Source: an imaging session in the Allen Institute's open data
# One picture in eight commands a patch of VIP interneurons

VIP interneurons in visual cortex are often described as reporters of the animal's state: the mouse runs, and they fire. In this small patch of primary visual cortex, what was on the screen mattered as much. A mouse watched eight natural pictures for an hour, and 13 of its 14 recorded VIP cells responded best to the same one. Under the other seven, the cells were on average less active than in front of a blank screen, and they could stay nearly quiet through long bouts of running. The contrast grew as the hour passed. Activity under the seven roughly halved, while the response to the one did not fade.

## The cells and the experiment

VIP cells are inhibitory neurons named for a peptide they make, vasoactive intestinal peptide. Other work has established that they mainly inhibit somatostatin interneurons, which in turn inhibit both the excitatory pyramidal cells and the VIP cells themselves (summarised by Dipoppa et al., 2018, Neuron). Active VIP cells can therefore lift inhibition from the surrounding cortex. Because VIP and somatostatin cells inhibit each other, a modest advantage for either side can become a large one. Only the VIP side of this contest was recorded here.

The cells lay 175 micrometres deep, in layer 2/3, in a male mouse almost six months old. They carried the calcium indicator GCaMP6f and were imaged 31 times a second for the Allen Institute's Visual Behavior project. Activity is given as the percentage by which fluorescence exceeded its resting level, and differences between such values are called points. That level includes a large background, so the percentages understate the true changes, most of all in dim cells.

The mouse had learned, with other pictures, to lick for water when a repeating picture changed. It had met the present eight in just one earlier session. On this day the spout was withdrawn, so it watched without reward, free to run on a disc. Each picture flashed for a quarter of a second every three quarters of a second, typically 12 times in a stretch, before another replaced it. The hour held 356 changes and 188 omitted flashes. Five minutes of grey screen came before and after, and ten showings of a 30-second film ended the session.

## Nearly all the cells favour the same picture

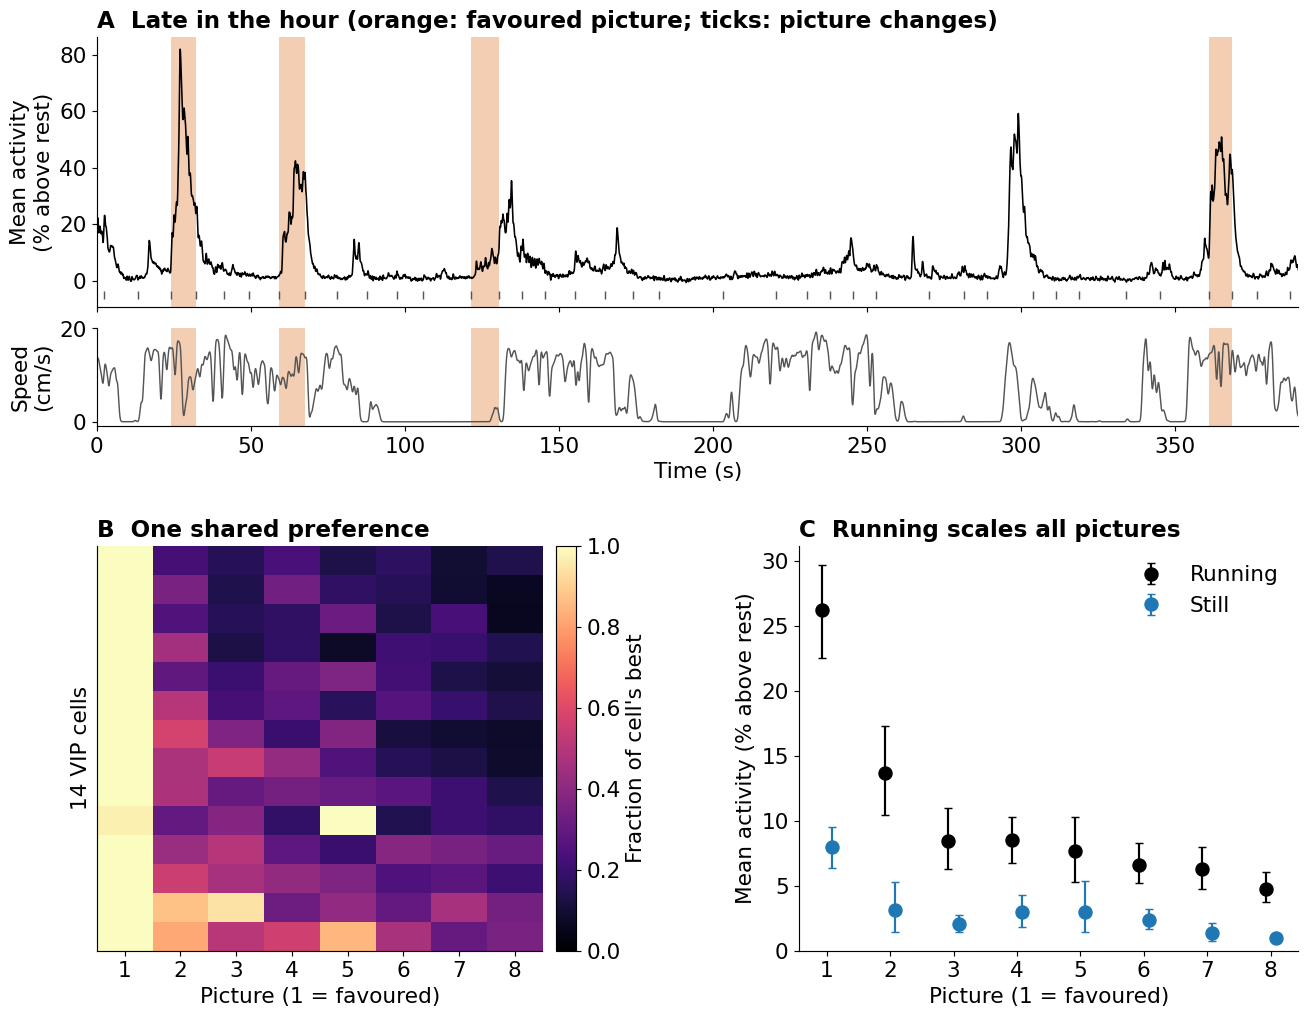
*Figure 1. A: mean activity of the 14 cells, with running speed below. B: each row is one cell's activity under the eight pictures. C: activity by picture and behaviour, with 95% intervals.*

Once a stretch was under way, the favoured picture (im062 in the Allen collection) held the population 22% above rest. The other seven averaged 6.2%, a 3.6-fold difference, and the runner-up reached 10%. The favoured picture occupied 12% of the hour but accounted for 62% of the most active moments, meaning the top twentieth. The one dissenting cell ranked it a close second. Chance does not produce a lead like this: with the picture sequence slid out of register with the recording, no picture ever exceeded about 12%.

Running speed, pupil size, gaze and brain movement did not differ detectably between the favoured picture and the rest. The preference also held in a motionless animal. In the five favoured stretches during which the mouse never moved, activity averaged 8.6%, against 1.4% in 29 such stretches of other pictures. The faint glow from surrounding VIP fibres shared the preference, but it was less than a tenth the size of the signal in the cell bodies, and removing it left the ratio at 3.7.

The cells were not 14 independent voters. Even after picture, running and pupil were accounted for, a typical pair rose and fell together with a correlation of 0.40. The likely reason is shared input. Neighbouring VIP cells look at about the same part of the screen, and they probably pool many of the same pyramidal cells and are restrained by the same somatostatin cells.

Why this picture won is unknown, because the pictures themselves were not available for inspection. VIP cells in this area are known to prefer faint moving gratings and to be suppressed by strong ones (Millman et al., 2020, eLife). One guess is that the favoured picture put a low-contrast region over this patch's part of the visual field, enough to excite VIP cells without recruiting their rivals. If so, another patch of cortex should have another favourite.

## Running multiplies what the picture allows

The mouse ran during 63% of flashes. Running raised activity under the favoured picture from 8.0% to 26%, and under the other seven from 2.3% to 7.9% (Figure 1C). The amounts added were very different, but the factors were similar, 3.3 and 3.4, each uncertain by about a quarter. The favoured picture in a still mouse thus produced as much activity as an ordinary picture in a running one. Every cell was boosted, by between about two and six times.

The effect levelled off at about 8 centimetres per second, so the cells registered whether the mouse was running better than how fast. A wide pupil without movement added nothing detectable. Once the mouse had been still for three seconds, activity under ordinary pictures was 1.8% when the pupil was widest and about 1.6% otherwise.

Picture identity alone predicted 34% of the variation in activity between stretches, on data held out for the test. Running and pupil together predicted 14%. Adding the two sources gave 49%, and letting running scale each picture's effect gave 56%. The picture's lead rests on the large peaks under the favourite: when every doubling of activity counted equally, picture predicted 21% and behaviour 28%. Much remained unexplained, including occasional large bursts under ordinary pictures, such as the one during a short run near 300 seconds in Figure 1A.

That running excites VIP cells is well established (Pakan et al., 2016, eLife), and it is usually attributed to acetylcholine from the basal forebrain. A steady drive of that kind could bring the cells near threshold, leaving the picture to decide how far they cross it. The multiplication need not happen at synapses, since a firing threshold and a nonlinear indicator can both make added inputs look multiplied.

## Over the hour, the other pictures fade

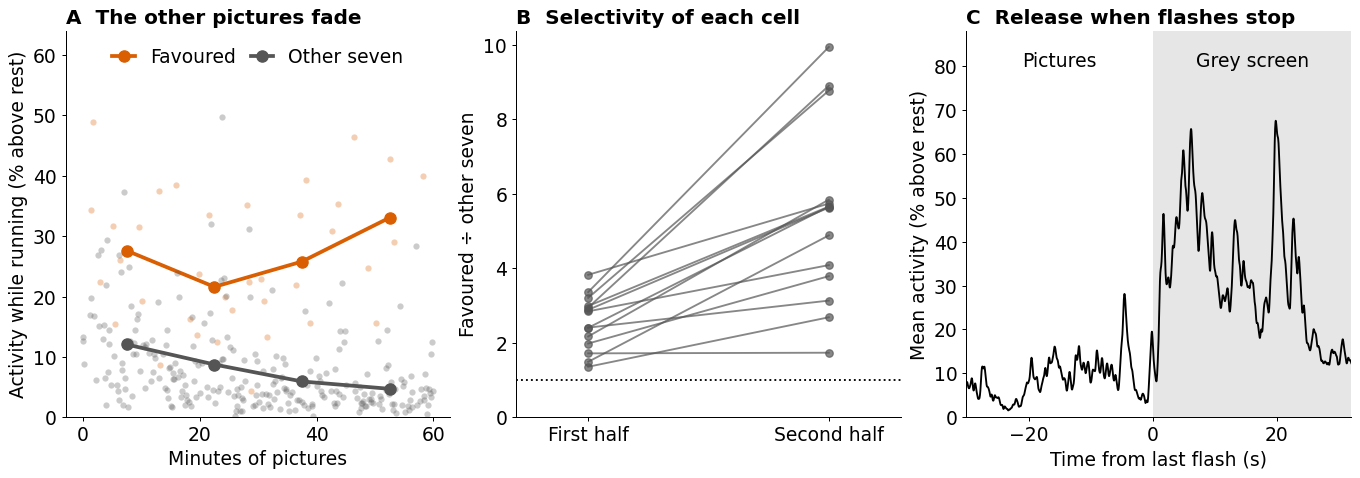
*Figure 2. A: faint dots are single stretches of one picture, and lines join 15-minute means, with no allowance for focus drift. B: each line is one cell, during running. C: the end of the picture sequence, through which the mouse kept running.*

During running, activity under the seven ordinary pictures fell through the four quarters of the hour, from 12.1% to 8.7%, 5.9% and finally 4.7%. Six of the seven pictures lost ground between the first half and the second. The favoured picture gave 24% in the first half and 29% in the second, a difference within the uncertainty. For the median cell, the ratio of favoured to ordinary activity rose from 2.6 to 5.6. It rose in 13 cells and was flat in one.

The cells converged as well. Eleven had the favoured picture as their best in the first half, and all 14 did in the second. A typical cell's profile across the eight pictures correlated at 0.83 between halves. Without the favoured picture that figure was 0.58, so the lesser preferences were less stable.

Simple drowsiness does not fit. The mouse ran equally fast in both halves, its pupil was 12% wider in the second, and population activity during running on the grey screen was no lower after the hour than before it (20% against 19%).

Drift of the focal plane is a more serious rival. Some cells brightened threefold or more and others dimmed to a fraction of their starting brightness, including the two that were most active at first. But a change of focus should scale a cell's responses to all pictures alike. Measured against each cell's own changing brightness, activity under ordinary pictures still fell by 47% from the first quarter to the last, rather than about 60%, while that under the favoured one rose by about 40%. In the five steadiest cells, grey-screen activity also rose, doubling across the session. The widening gap is therefore better established than how much of it is loss on one side or gain on the other.

In mice performing this task, novel pictures drive VIP cells and long-familiar pictures suppress them (Garrett et al., 2020, eLife). This session may have caught part of that transition, proceeding without reward and at different rates for different pictures. Strengthening inhibition from somatostatin cells would produce it, as would weakening excitation. One hour cannot distinguish lasting learning from habituation that would be gone the next day.

## Ordinary pictures hold the cells below their blank-screen level

When the flashes ended, the cells came alive (Figure 2C). Activity averaged 8.8% over the last 30 seconds of pictures and 33% over the first 30 seconds of grey. All 14 cells rose, although running speed stayed at 14 to 15 centimetres per second.

This was more than a brief rebound. During running, ordinary pictures in the last quarter of an hour gave about 5%, against 20% over the following five minutes of grey and 16% if the first minute is left out. Every cell showed the difference, and it held in the still mouse too, at 1.7% against 6.6%. At the start of the session the gap had been smaller, 12% against 19%, and two of the seven pictures still matched the grey level.

Late in the hour, in the running mouse, the favoured picture gave about 33% and exceeded the five-minute grey average in all 14 cells. The first nine seconds of grey, the length of a typical stretch, gave even more, at 41%. Release from the other pictures could therefore supply much of the favoured level. The evidence that this picture also excites the cells comes from its individual flashes, described below.

Even ordinary flashes were followed by a small rise, averaging about 1.5 points at its peak during running. These pictures therefore seem to deliver brief excitation on top of a longer-lasting suppression. Fast input from pyramidal cells, combined with inhibition that outlasts each flash, would account for both. Judged by the flash responses alone the cells would be called excited, and judged by their mean level they would be called suppressed.

## Repeats of the favoured picture add up

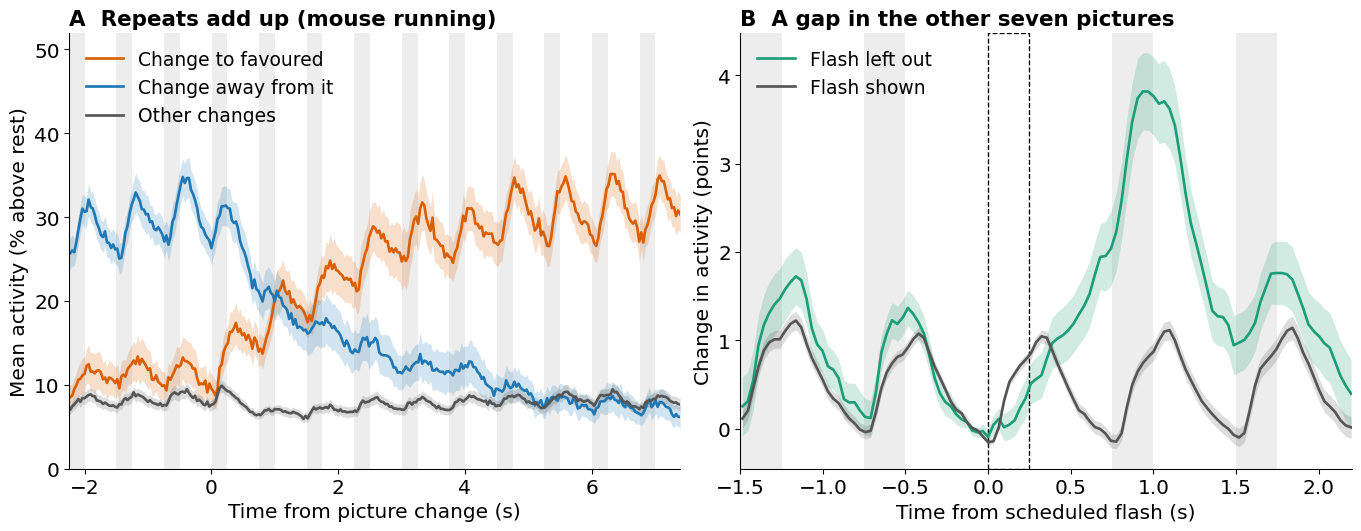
*Figure 3. Grey bars mark flashes, and bands show standard errors. A: activity around picture changes. B: activity around an omitted flash (dashed outline), relative to the level just before it.*

The favoured response did not wear off with repetition. In the running mouse, activity averaged 14% around the first flash and 31% over the fifth to tenth. Each flash, first or later, added a similar step of about 7 points at its peak. When the picture was replaced, the calcium signal drained away with a time constant of about 2.4 seconds, lingering several flashes into the next picture.

Much of this staircase is probably calcium accumulating faster than it clears. Firing may also have grown, since activity inferred from the fast calcium transients was 2.6 times greater on later flashes, but that estimate is sensitive to the indicator's nonlinearity. A build-up would agree with the finding that VIP cells grow more responsive over seconds of continued stimulation (Heintz et al., 2022, Nature Communications).

Changes between ordinary pictures left a smaller, two-phase mark. Between 80 and 200 milliseconds after onset the new picture evoked 1.9 points, against 0.8 when the same picture was a repeat. By the end of the following grey interval, activity lay 0.8 points below that after a repeat. The running mouse slowed briefly after flashes, and more so at changes even with no reward on offer, but both phases survived when its pace was allowed for. Neither was detectable in the still mouse. A plausible reading is that a fresh picture recruits unadapted pyramidal cells, which excite VIP cells first and their inhibitors a moment later.

## A missing flash lets half the cells climb

When a flash of an ordinary picture was omitted, activity rose steadily through the gap, gaining 1.7 points before the next flash (95% interval 1.0 to 2.4; Figure 3B). Seven of the 14 cells clearly took part. The gain was 2.7 points in the running mouse and only 0.8 in the still one, but speed and pupil did not change during the gap itself. The returning flash carried activity to 3.8 points about 0.2 seconds after its onset, and then it dropped quickly. The 21 omissions of the favoured picture had the opposite outcome, a fall of 3.7 points, as the accumulated signal decayed without a flash to renew it.

Omission ramps are typical of VIP cells viewing familiar pictures and are weak with novel ones (Garrett et al., 2020). Here the ramp appeared to grow, from 0.5 points in the first half hour to 2.7 in the second, as if the cells were learning to expect the flash. The evidence for that is weak. Early omissions began from a higher level, whose decay could hide a ramp. With starting level and running allowed for, the growth shrank to 1.0 point and was indistinguishable from zero. Inferred firing during the gap was about the same in both halves.

The simplest account needs no prediction. Ordinary pictures hold these cells down, and an omission gives them a little longer to recover towards their grey-screen level. Electrical recordings in the same task likewise found that visual cortical firing ramps smoothly through the moment of the missing flash (Nitzan and Buzsáki, 2025, Science Advances).

## The largest event recruits even the quietest cell

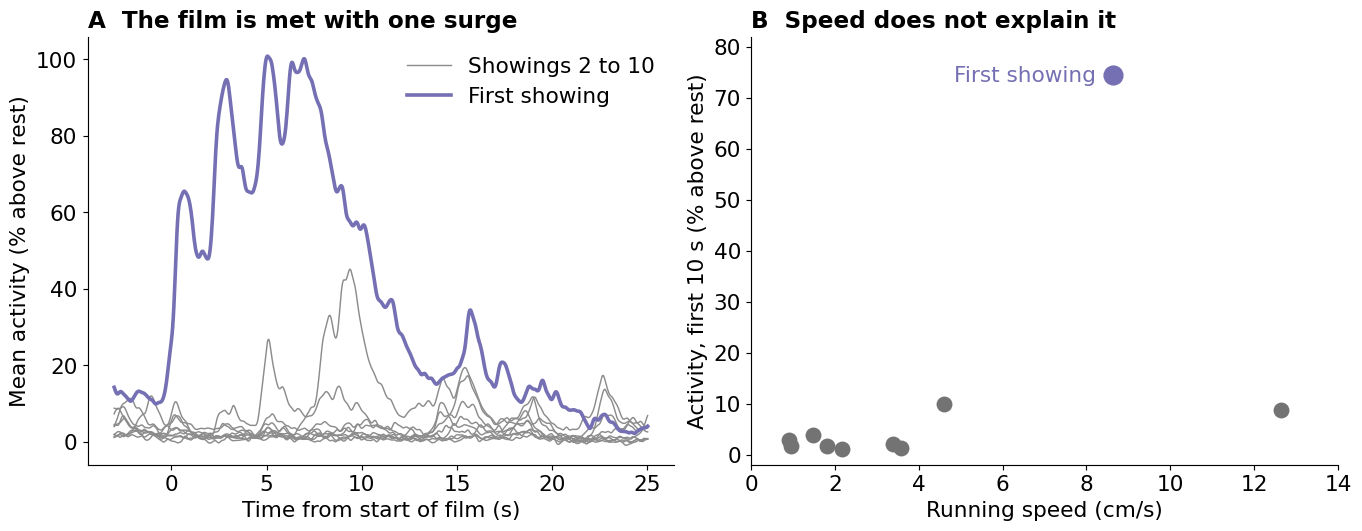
*Figure 4. A: mean activity during the ten showings of the same film. B: activity against running speed over the first ten seconds of each showing.*

The strongest activity of the session came when the film began. Over its first ten seconds the population averaged 74% above rest, far beyond the best earlier ten seconds at 48%. The same footage on the nine later showings gave an average of 3.7% and never more than 10%. Every cell responded most on the first showing. On one later showing the mouse ran faster and the cells reached only 8.7%.

Neither the footage nor running is enough to explain this. The first showing broke five minutes of blank screen, but so did the first pictures of the session, and they produced no surge (13%, against 15% just before, in a slowly running mouse). One guess is that sudden motion met rested excitatory inputs together with a jolt of arousal. This is a single event, during which the pupil was poorly tracked, and surprise cannot be separated from recovery from adaptation.

All 14 cells had a reliable average rise after flashes, reaching half its height between about 70 and 270 milliseconds after onset, depending on the cell. One was far quieter than most, however. It exceeded 20% above rest for only 27 seconds of the 75 minutes, nearly all in four episodes. One was the film surge, and during these episodes its neighbours were typically at about the top 1% of their range. The cell was dim and growing dimmer, which exaggerates its silence, but its large bursts were the rarest even relative to its own brightness. It may be a high-threshold member of the same group, firing strongly only when the shared drive is extreme.

## What this suggests about the circuit

These are 14 cells from one patch in one mouse. Two of them were faint and irregular enough to be fibres rather than cell bodies, though leaving them out does not alter the picture preference. Wholly silent cells would not have been found at all. Within those limits, the recording shows a local VIP population whose activity depends jointly on what is seen, whether the animal is moving and how long it has been watching.

The consequence for the rest of the cortex is an inference, and not a certain one, since running can also excite somatostatin cells during visual stimulation (Pakan et al., 2016). If these VIP cells do suppress them, running would not lift inhibition everywhere at once. It would do so mainly where the local content of the scene lets VIP cells fire, and perhaps for fewer scenes as they become familiar. Recording somatostatin cells in the same patch would test this. They should be quietest under the one picture that the VIP cells favour.

